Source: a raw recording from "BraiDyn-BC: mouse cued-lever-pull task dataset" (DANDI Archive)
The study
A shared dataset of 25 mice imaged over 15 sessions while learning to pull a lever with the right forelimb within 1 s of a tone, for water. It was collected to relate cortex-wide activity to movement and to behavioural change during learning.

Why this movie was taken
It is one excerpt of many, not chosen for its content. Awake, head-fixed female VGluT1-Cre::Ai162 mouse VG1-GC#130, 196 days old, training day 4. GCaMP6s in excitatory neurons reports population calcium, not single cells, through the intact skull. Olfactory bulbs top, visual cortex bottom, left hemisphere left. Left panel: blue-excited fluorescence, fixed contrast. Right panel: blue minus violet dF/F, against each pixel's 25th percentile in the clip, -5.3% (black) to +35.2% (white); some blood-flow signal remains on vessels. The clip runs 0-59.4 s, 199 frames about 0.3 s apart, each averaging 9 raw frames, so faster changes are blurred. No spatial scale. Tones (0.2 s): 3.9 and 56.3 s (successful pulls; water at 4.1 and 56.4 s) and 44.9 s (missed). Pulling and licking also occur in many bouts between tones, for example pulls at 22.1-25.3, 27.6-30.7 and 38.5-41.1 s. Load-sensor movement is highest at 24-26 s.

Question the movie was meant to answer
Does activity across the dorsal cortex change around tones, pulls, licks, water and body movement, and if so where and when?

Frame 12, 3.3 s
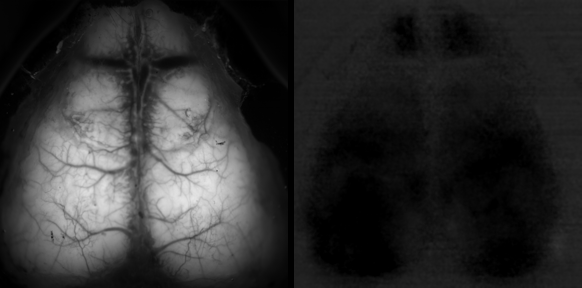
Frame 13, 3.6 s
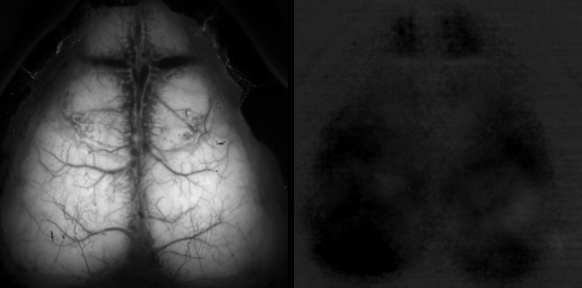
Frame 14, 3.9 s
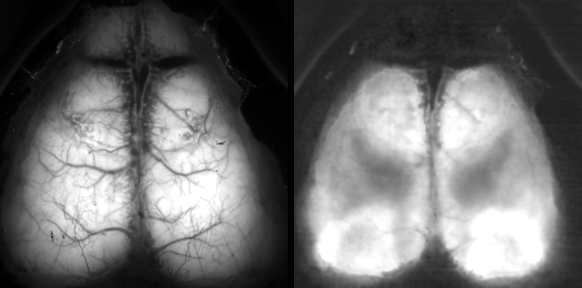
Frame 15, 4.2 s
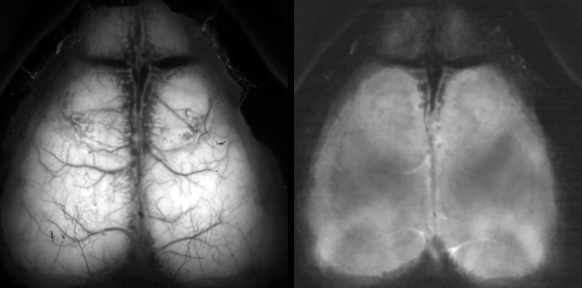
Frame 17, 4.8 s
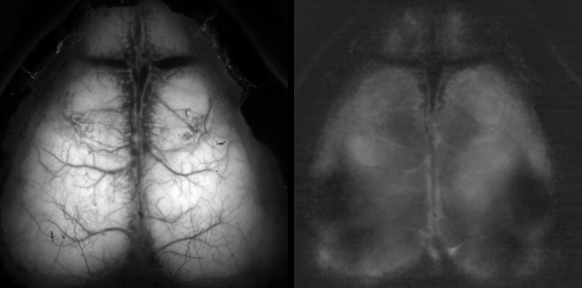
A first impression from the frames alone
One exceptionally large, brief cortex-wide volley that largely collapses within about a second. Seen: from the deep quiet at 3.3-3.6 s, excitatory populations on both sides jump in one 0.3 s step to the largest cortical signal of the clip, reaching the display limit posteriorly, are already much lower at 4.2 s and have broken up regionally by 4.8 s. The other volleys (17.4, 21.3, 45.0 s) are weaker. Known: some transgenic lines with broad cortical GCaMP6 expression show brief, high-amplitude interictal-like events. Inference: tone alerting, startle, arousal from drowsiness, bout onset and an aberrant synchronous event all fit. The sparing of limb cortex and match to the weaker volleys favour a physiological network, but the amplitude is an outlier that could distort any tone-triggered average.

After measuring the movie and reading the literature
A big cortex-wide flash, but not unique
A sudden, roughly half-second burst of activity across almost the whole top of a mouse's brain at a tone is real and the largest in six one-minute clips, but smaller bursts with a similar map occurred eight times away from tones in the same mouse, four of them within a third of a second of a pull or lick bout starting.

What cannot be tested comes first: these files have no 30 Hz data, pupil or face video, or LFP, so the cause of this event stays open.

The event itself is real. In the 0.3 s frame beginning at 3.9 s, mean cortical signal jumps from -2.8 to 26.5%, then falls to 17.4, 10.0, 6.5 and 3.0%. It is present in uncorrected blue fluorescence (28.3%), without image shift or repeated frames, while the olfactory bulbs change by about two points; illumination and movement cannot explain it. Nearly all dorsal cortex takes part. The limb/trunk band is weakest, but the 5th percentile of the step is still +19%, so 'sparing' is too strong.

It is the largest event in all six clips, but not the only one of its kind. The same animal shows brief events of 24.2, 24.0 and 20.5 points on other days, and all three other mice show smaller ones. The comparison is approximate: baselines are set per clip, and averaging shrinks events that straddle two frames. Sharp events do not share one map; some are anterolateral. Eight other rises in mouse 130 do share the visual-plus-medial-frontal map of frame 14 (r 0.60-0.88), none at a tone.

Was it the tone? None of 25 other tones, nine in this mouse, gave an event of this size, though two of the nine arrived when activity was already high. One coincidence by chance is about 15% likely. The tone may still have triggered or enlarged it.

Was it bout onset? All 8 similar rises fall within 1.5 s before a pull/lick bout (4.2 expected, p=0.006), and 4 of 8 within 0.3 s (0.75 expected, p=0.004). But those four share a frame with the bout onset, so which came first is unresolved, and the other four lags (0.8-1.4 s) are no better than chance alone. Only 8 of 43 bouts had such an event. Sharp events chosen without the map gave 5 of 9 within 1.0 s (p=0.18). Mouse #99, with no licks or pulls, still had three sharp events. So a bout relation is suggested in one mouse, not established, and a bout is not required.

An interictal-like origin remains possible: >10% flashes are documented in related GCaMP6 lines (PMC5604087). Population activity before movement is known too (PMC5383702; PMC9671502). What is left as new is a description in this line. The source paper does not discuss such events in the passages read; its Fig. 7 caption describes traces that might contain them.

One practical warning survives: a tone-aligned average over few trials could be dominated by one such volley (inference).

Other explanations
1. Aberrant interictal-like event of a GCaMP line: about 0.25. For: >10% dF/F, brief; 10 sharp events in three clips of mouse 130; several followed by an undershoot (day 1 event 6: 17.0 to -5.5); 3 in mouse #99 without licks or pulls. Against: maps vary (anterolateral on day 5 at 37.2 s); amplitudes are graded with no obvious separate cluster; some timing relation to bouts. Not excluded: widths are unresolved at 0.3 s and there is no LFP.
2. Tone-evoked alerting or startle as sole cause: about 0.2. For: exact coincidence, quiet before it; the 44.9 s tone was followed within a frame by a medial/posterior rise (map r 0.32). Against: 0 of 9 other tones in mouse 130 matched it; rises were at most 13.6, mostly 1-2 frames later. Two of those nine tones (56.3 s here, 52.3 s on day 5) arrived with activity already high, so about 7 are a fair test. A kernel fit puts onset at -0.06 to +0.02 s from frame start, early for a sensory response, but the tone time is rounded to 0.1 s and the kernel is assumed. About 10 sharp events and 10 tones over 597 frames make a chance same-frame coincidence roughly 15% likely (inference).
3. Lick/pull motor activity (4.0, 4.1 s): probably contributes to frames 15-18, where limb somatosensory cortex becomes relatively strongest; poor for the initial map.
4. Illumination, motion or haemodynamic artefact: <0.03.

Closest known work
Nearest: PMC5604087 (Steinmetz 2017; passages opened): large (>10% dF/F widefield) brief interictal-like flashes in GCaMP6 lines, identified by prominence vs width and LFP. Same: size, brevity, recurrence. Differs: no Ai162 in the lines I read; mainly Emx1-Cre;Ai93; 1/5 Slc17a7-Cre;Camk2a-tTA;Ai93 mice with full-hemisphere windows affected; fast sampling and LFP. Left as new: only a description of such brief wide events in four VGluT1-Cre::Ai162 mice, of unsettled cause, with a possible bout relation in one mouse.
PMC5383702 (Zhang 2017; passages opened): M1 and V1 population Ca2+ transients precede movement onset by about 50-150 ms. Same: motor and visual cortex active around movement onset. Differs: fibre photometry, freely moving.
PMC9671502 (Mitelut 2022; passages opened): widefield activity predicts self-initiated lever pulls seconds ahead. Differs: slow averaged/decoded dynamics, not sharp volleys.
PMC12871110 (passages opened): motifs and activity-movement coupling before spontaneous forepaw movements; no giant event in what I read.
PMC13738511 (opened, abstract only available): resting rotational phase predicts cue response; no brief volleys mentioned.
PMC7758730 (abstract only in search): global cortical state change with task engagement.

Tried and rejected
Lamp flicker, exposure change, motion, repeated frames: rejected. A reliable tone response of this size: 0 of 25 other tones. A separate small-width, high-amplitude cluster: not seen, but widths are unresolved at 0.3 s. One stereotyped map for all sharp events: rejected; several large ones are anterolateral, r about -0.15. First map correlation failed (NaN for day 5) and was redone in a check. Circular-shift null (p 0.004, 0.03, 0.008, 0.001 for 0.3, 0.6, 1.0, 1.5 s) replaced by a fairer inter-bout null (p 0.004, 0.027, 0.006 for 0.3, 1.0, 1.5 s). Regional boxes in a check were hand-placed and did not isolate the dim band; not used to claim sparing. Not run: map matching and a bout-timing null in the other mice. Their sharp events had lags of 0.3 and 0.0 s (#129) and 0.3, 0.8, 0.9 and 1.7 s (#122), listed in a check without a null.

